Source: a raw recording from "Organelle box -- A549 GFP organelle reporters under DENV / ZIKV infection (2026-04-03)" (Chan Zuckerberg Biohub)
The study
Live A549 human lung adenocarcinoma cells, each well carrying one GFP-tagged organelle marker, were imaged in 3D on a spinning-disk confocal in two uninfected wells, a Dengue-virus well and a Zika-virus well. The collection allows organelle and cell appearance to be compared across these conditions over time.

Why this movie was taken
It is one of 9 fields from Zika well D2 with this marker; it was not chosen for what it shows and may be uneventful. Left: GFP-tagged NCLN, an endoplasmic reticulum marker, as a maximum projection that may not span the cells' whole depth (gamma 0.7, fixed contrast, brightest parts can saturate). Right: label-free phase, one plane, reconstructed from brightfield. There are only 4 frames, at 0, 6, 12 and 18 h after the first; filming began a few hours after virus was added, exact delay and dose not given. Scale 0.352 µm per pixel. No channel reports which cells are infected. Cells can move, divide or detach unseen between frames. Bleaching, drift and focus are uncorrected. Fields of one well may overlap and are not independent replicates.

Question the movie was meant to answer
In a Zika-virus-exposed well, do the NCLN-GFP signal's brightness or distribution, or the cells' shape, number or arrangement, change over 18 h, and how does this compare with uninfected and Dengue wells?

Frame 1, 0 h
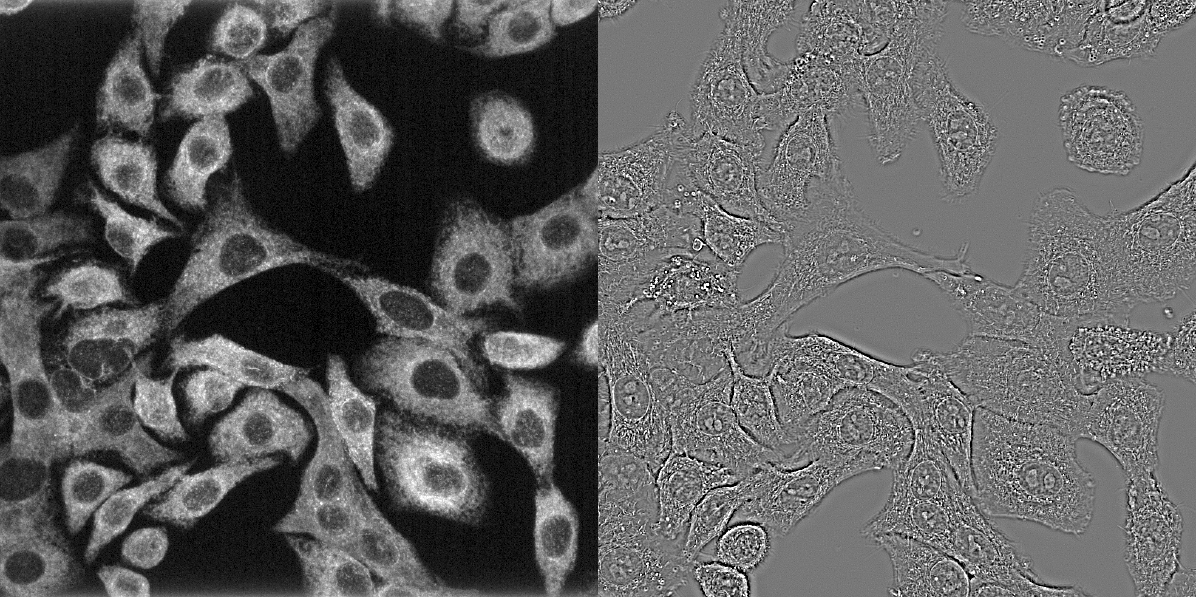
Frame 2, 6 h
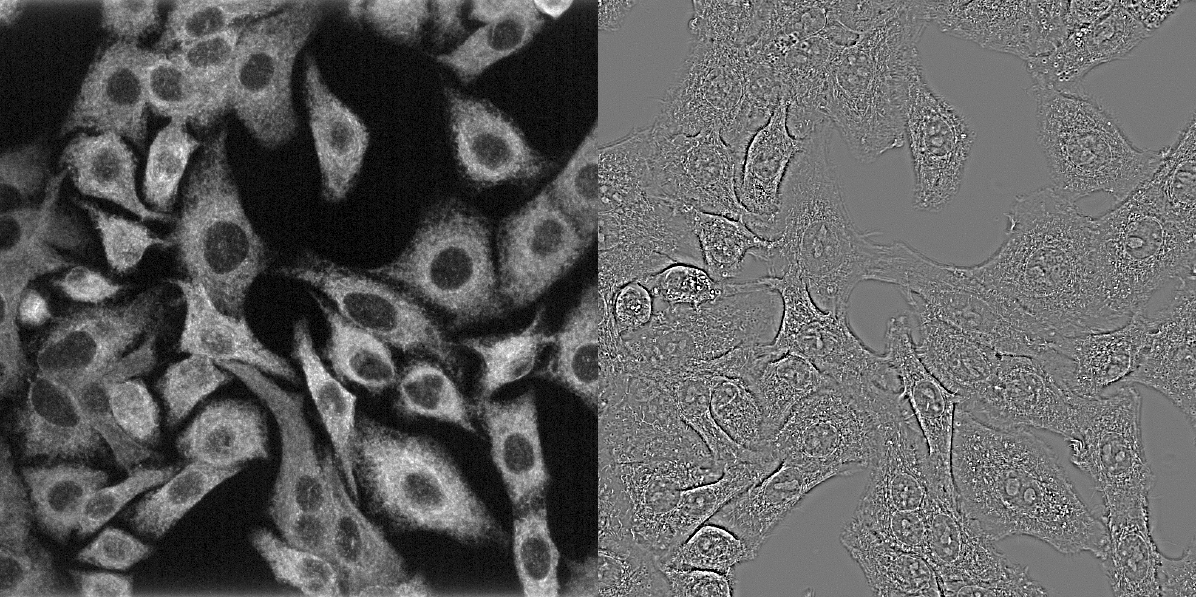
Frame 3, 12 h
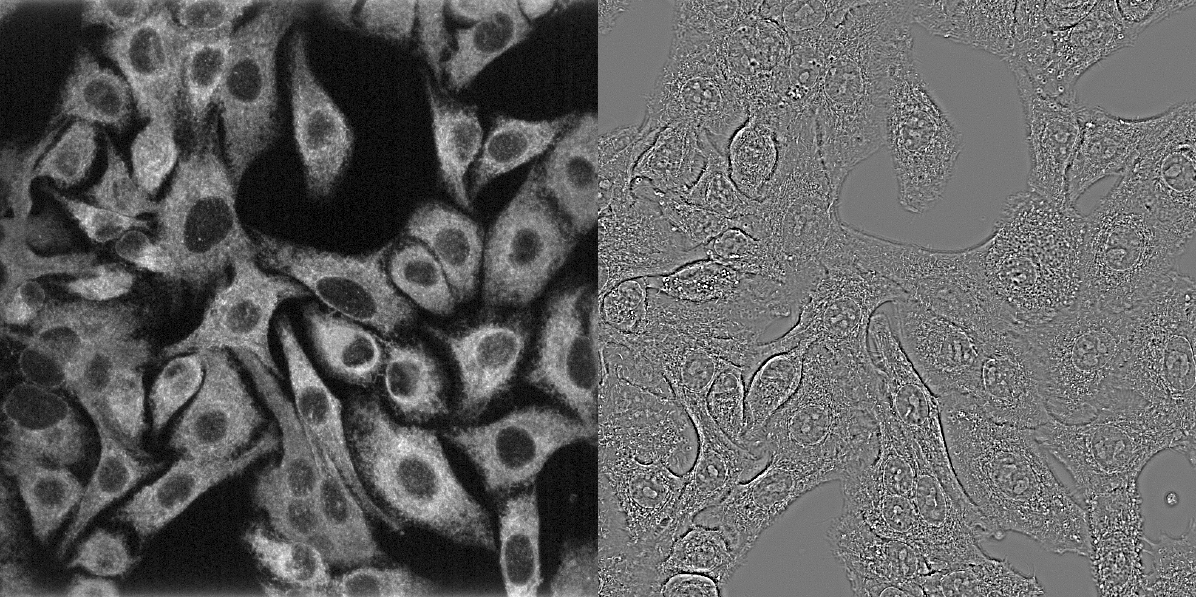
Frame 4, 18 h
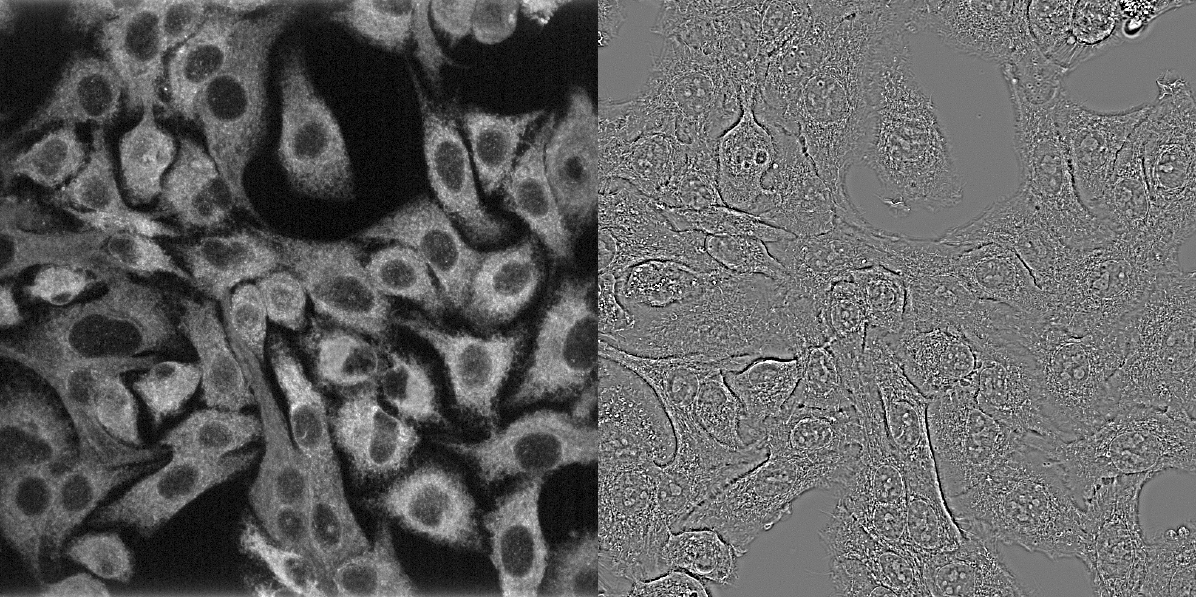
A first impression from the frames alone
Probable sisters build mirror-image ER masses on a side already set at 6 h. From 6 h the nuclei lie toward the presumed sister and most ER lies away from it. By 18 h both masses have formed on those same sides. The matched timing suggests a shared starting state, such as infection inherited from one mother. The matched geometry suggests that polarity left by division, perhaps nuclear or centrosome position, chooses where the ER compacts. Descent from the single large cell seen at 0 h is inferred, and independent infection or a noninfectious sister state could also match.

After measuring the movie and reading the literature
Sister-like cells compact ER on opposite sides
In one pair of neighbouring cells, probably sisters born during filming, the nuclei stay facing each other while the ER gathers on the far sides into dense masses like those known from Zika infection, but uninfected pairs show the same facing arrangement and the two masses appear one after the other.

The tests that would settle the claim, tracked sisters against unrelated touching neighbours with infection and centrosome labels, cannot be run on four frames without those labels. The one comparison possible within the field goes against a rule: of two probable sister pairs, one is mirrored and one is not.

What is seen is a single pair. One large cell at 0 h is replaced by two compact cells at 6 h, with nuclei of about 60% of its area and neighbours in place; division is inferred. From 6 to 18 h each nucleus lies toward the partner and the ER lies away, within 24 degrees of straight away in 6 of 6 measurements, one from a hand outline. By 18 h both cells have a bright, smooth ER mass indenting the nucleus.

The claimed matched timing is not supported beyond the final frame. The left cell's ER is partly smooth at 6 h and clearly so at 12 h; the right cell's has no smooth pixels until 18 h. The real lag could be minutes or many hours.

The geometry does not need virus. In uninfected well B2 two pairs have nuclei together and ER in outer caps, with no smooth pixels in any of 6 caps measured. A catalogue of close neighbours found no excess mirroring in any condition, but recovers only 2 of 7 cases visible by eye, so it neither supports nor refutes sister matching.

The compaction does follow the infected wells: large smooth patches at 18 h in 4 of 4 infected fields and 0 of 2 uninfected. The measure is imperfect, with early hits in uninfected, Dengue and Zika fields, and only one well per virus was available. An apparently solitary ZIKV_4 cell also forms such a mass, so no sister is required. Published work describes these compartments (PMC10754076; PMC8699624; PMC7708840).

Could the data handling have made it? A maximum projection can hide ER above or below a nucleus and can make stacked ER look like a smooth bright mass, and size reduction lowers texture; so the depth and true density of the masses are untested. It would not readily put two nuclei on facing sides in three frames, and the phase plane shows the same nuclear positions. Saturation is negligible.

The economical reading is that ER already displaced to the outer side was later compacted by infection. Inherited infection or instructive polarity remain untested. Only the mirrored placement in one pair is left as unreported in the papers opened.

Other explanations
A. Infection inherited from one mother gives matched timing (about 25%; compatible with the above). For: probable division between 0 and 6 h, both compacted by 18 h. Against: B lags A by a frame; independent infection predicts the same. Test needed: infection reporter and lineage; cannot be run here.
B. Polarity left by division (centrosome, Golgi) instructs the side (about 15%). For: side unchanged for 12 h in both cells; Zika viroplasm associates with the centrosome (PMC8699624). Against: 1 of 2 probable pairs in this field is unmatched; an apparently solitary ZIKV_4 cell builds a mass with no mirrored partner. Test needed: centrosome label, and tracked sisters against unrelated neighbours; cannot be run here.
C. Chance or crowding of unrelated neighbours (about 15%). The pair catalogue gave no excess of mirroring over independence (ZIKV 22% against 23%, n=82; DENV 10% against 12%, n=29; uninfected 17% against 16%, n=36; at 18 h alone ZIKV 9 of 25 against 8.4 expected). But it recovers only 2 of 7 mirror cases visible by eye (main pair 1 of 3 frames; uninfected 1 of 4), so this null carries little weight either way.
D. Imaging artefact (under 3%): see full report.

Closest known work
Nearest: PMC10754076 (opened, passages): Zika and Dengue concentrate ER into perinuclear main replication compartments, rising from about 16 h post infection, by clusters merging and moving to the nucleus without needing microtubules. Same: live juxtanuclear ER compaction. Differs: HeLa, another ER marker; no sister comparison in passages read. Left as new: only the mirror placement in one probable sister pair.
PMC8699624 (opened, passages): Zika ER condenses into a viroplasm organised around the centrosome; formation not significantly impaired without centrosomes. Bears on rival B; no sister pairs in passages read.
PMC7708840 (opened, passages): perinuclear crescent of dense tubular ER in Zika cells; no lineage in passages read.
PMC9640912 (opened, passages): live ER and infection reporter for Dengue; no daughter or mitosis passage returned.
PMC7290758 (opened, passages): compact Golgi in daughters after mitosis, RPE1 cells; no infection-type ER mass.
PMC13517270 (opened, passages): NS3 alone assembles a juxtanuclear ER compartment; no lineage in passages read.
Searches for infected sisters or mirrored sister polarity: no direct match in the results shown.

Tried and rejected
Automatic mask of B at 18 h, merged with the cell below: replaced by a hand outline after viewing.
Pair catalogue as a test of sister matching: demoted, because it finds only 2 of 7 known cases.
Looser smoothness threshold without an area cut: flags uninfected fields too; its printed output was cut off at the last uninfected movie. With the cut of 180 px that field has none. The cut was chosen after seeing a check.
Montage of all detector hits: many late infected hits are discrete juxtanuclear masses, but some, chiefly early ones and a few in Dengue, are plain smooth cytoplasm.
ZIKV_4 candidate pair at 18 h: two smooth masses (64 and 173 smooth pixels) on outer sides, but descent unknown, so not counted.

